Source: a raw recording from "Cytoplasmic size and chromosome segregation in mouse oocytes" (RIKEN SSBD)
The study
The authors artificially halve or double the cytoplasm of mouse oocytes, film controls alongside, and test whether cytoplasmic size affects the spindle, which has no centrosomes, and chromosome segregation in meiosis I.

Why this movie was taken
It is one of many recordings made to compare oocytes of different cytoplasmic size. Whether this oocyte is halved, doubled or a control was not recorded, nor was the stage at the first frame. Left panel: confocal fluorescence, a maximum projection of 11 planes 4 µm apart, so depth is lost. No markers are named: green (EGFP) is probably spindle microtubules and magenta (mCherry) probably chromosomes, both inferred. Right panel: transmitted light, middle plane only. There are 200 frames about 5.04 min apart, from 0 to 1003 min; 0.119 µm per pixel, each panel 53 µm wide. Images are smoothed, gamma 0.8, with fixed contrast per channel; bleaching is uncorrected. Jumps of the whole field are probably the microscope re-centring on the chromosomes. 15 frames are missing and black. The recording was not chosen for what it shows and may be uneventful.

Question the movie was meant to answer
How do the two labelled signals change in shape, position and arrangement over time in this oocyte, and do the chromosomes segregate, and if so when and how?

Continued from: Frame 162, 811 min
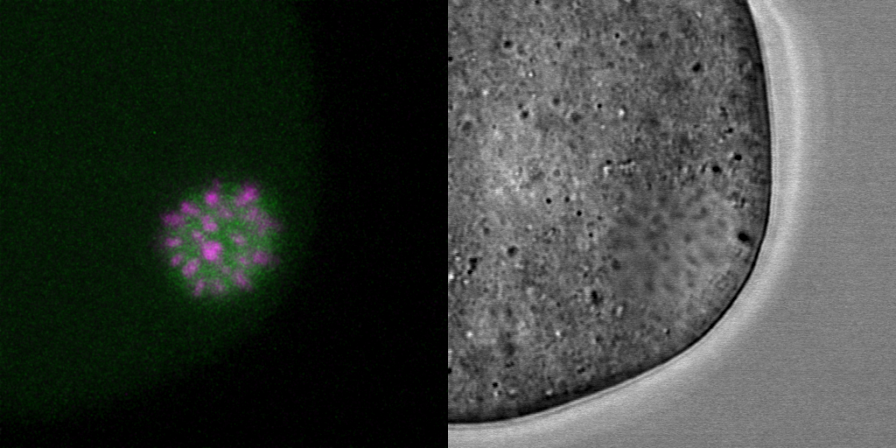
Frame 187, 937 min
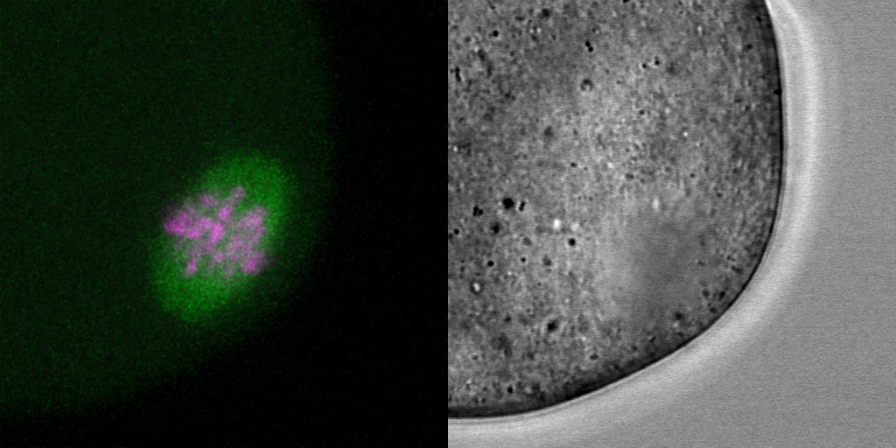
The oocyte remains in metaphase II, and its spindle has turned so that both halves are now visible on either side of the chromosomes. The plate stayed face-on as a rosette through 852 min. By 877 min presumed microtubules showed beyond two opposite sides, but they had partly foreshortened again by 897 min before re-emerging by 937 min. This back-and-forth fits rocking of the spindle or of the whole oocyte better than steady spindle growth.

The barrel now measures about 22 by 13 µm in projection, with broad, rounded ends and one ragged chromosome band across its middle. This directly supports the poles inferred above and below the plate. Chromatin has not split into two sets, so sister chromatids probably remain joined at centromeres by protected cohesin.

The long axis parallels the nearest cortex, as in other arrested mouse eggs, where actin flows and chromatin-induced Arp2/3 activity hold the spindle close. No second polar body is forming, consistent with continued cytostatic arrest.

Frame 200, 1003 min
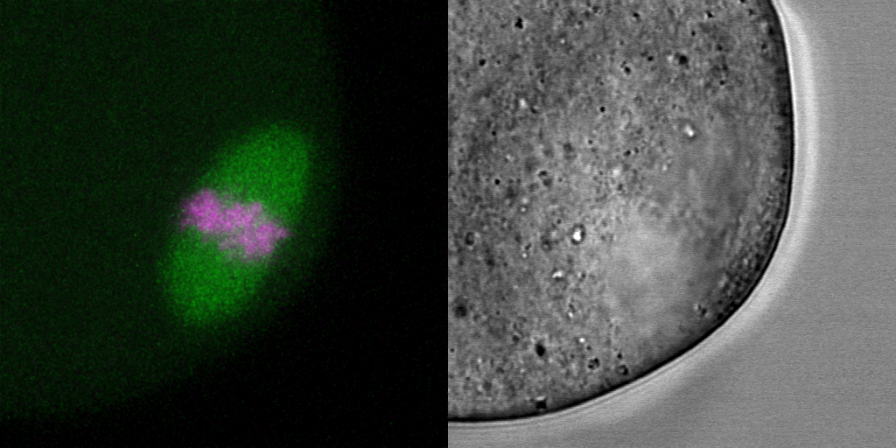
The oocyte ends the movie still in metaphase II, with its spindle now nearly side-on and its sister chromatids unseparated. The spindle's projected length held near 20–22 µm until about 963 min. It then turned progressively, and by 1003 min presumed microtubules reach about 26 µm along the axis and the chromosome band has thinned from roughly 11 to 6–7 µm. The band still spans about 12–13 µm across the spindle, as expected when a disc turns edge-on, so rotation probably explains most of the change, although some final alignment is possible. The 22 µm length and ragged band at 937 min were therefore tilted views.

The edge-on view strengthens the case for one compact plate between two broad poles. The spindle lies alongside the cortex, with no second polar body, as in other arrested mouse eggs (PMC8448345), probably held by cytostatic factor. Homologs thus segregated once, with anaphase first evident at 615 min, without visible laggards, followed by more than 6 h without anaphase II. This oocyte's size class is not recorded, and the partial view does not settle it.

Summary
Without centrosomes, this mouse oocyte probably organised microtubules around its chromosomes using chromatin signals, MTOCs and motors. Perinuclear microtubule patches drew into a ribbon at 10–30 min and then into scattered foci, and the germinal vesicle broke down between 50 and 60 min. Microtubules filled the chromosome mass and lengthened, at nearly constant width, into a barrel about 38 µm long by 141 min, spreading bivalents along it. The spindle meanwhile approached the cortex side-on, mostly before 192 min. Most bivalents gathered at the middle between 217 and 247 min and formed a compact plate by about 383 min, after some strayed and returned, while the spindle shortened to about 27 µm. From about 459 min the spindle turned, showing its plate face-on.

Anaphase I probably began between 610 and 615 min, as the cortex bulged. Two chromosome sets were clear at 620 min, and a polar body formed around the outer one. The neck tightened until at least 685 min, and the midzone dispersed by 706 min. The retained chromosomes entered a second spindle without a visible nucleus, while the polar body's set was last seen as a separate faint patch at 736 min. They held a metaphase II plate to 1003 min, probably under cytostatic arrest.

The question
The movie answers this largely but not completely. The presumed chromosomes go from a perinucleolar shell (0 min) to scattered bivalents, a band (267 min) and a plate (393 min). The presumed microtubules go from faint patches to a barrel, a midzone and a second barrel (1003 min). Homologs do segregate: the plate is intact at 610 min, changes at 615 min suggest anaphase, and 620–640 min show two sets and the forming polar body. No laggard is visible, and no sister separation follows.

The moment of separation is hidden by the end-on view. Individual chromosomes cannot be tracked, so correct segregation is unproven, as is abscission. Early cortical arcs suggest a diameter of about 75 µm, like an ordinary mouse oocyte (70–80 µm, PMC4728387), but later arcs are more curved and most of the cell is out of view. The unrecorded size class prevents any conclusion about cytoplasmic size.

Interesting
First, the spindle overshot to about 38–40 µm and then shortened. Roughly half of the initial fall to 31 µm came before the main gathering of bivalents, which argues against congression as its only cause. At first the spindle also widened, suggesting reshaping; later its summed signal fell, suggesting microtubule loss. I am fairly confident of the shortening, less of the cause, since tilt contributes later. Three-dimensional length measurements with timed kinesin-5 or chromokinesin inhibition would test it.

Second, the cortex bulged along about 25 µm while the spindle probably still lay parallel to it; the spindle swung toward end-on during anaphase. One chromosome set may win the cortex by symmetry breaking rather than prior orientation, as found for meiosis II in activated mouse eggs (PMC8448345). I am moderately confident, because projection and whole-cell rotation complicate the view. Volumetric imaging with actin and cortical markers, plus Arp2/3 or myosin inhibition, would test it.

Third, the retained chromosomes opened into a ring around microtubules at 706 min, as the midzone dispersed. The second spindle may begin inside the chromosome set, pushing it outward. My confidence is low to moderate, since old spindle remnants could look similar. Photoactivated tubulin marked in anaphase would distinguish old from new microtubules, and kinetochore markers would show attachments.

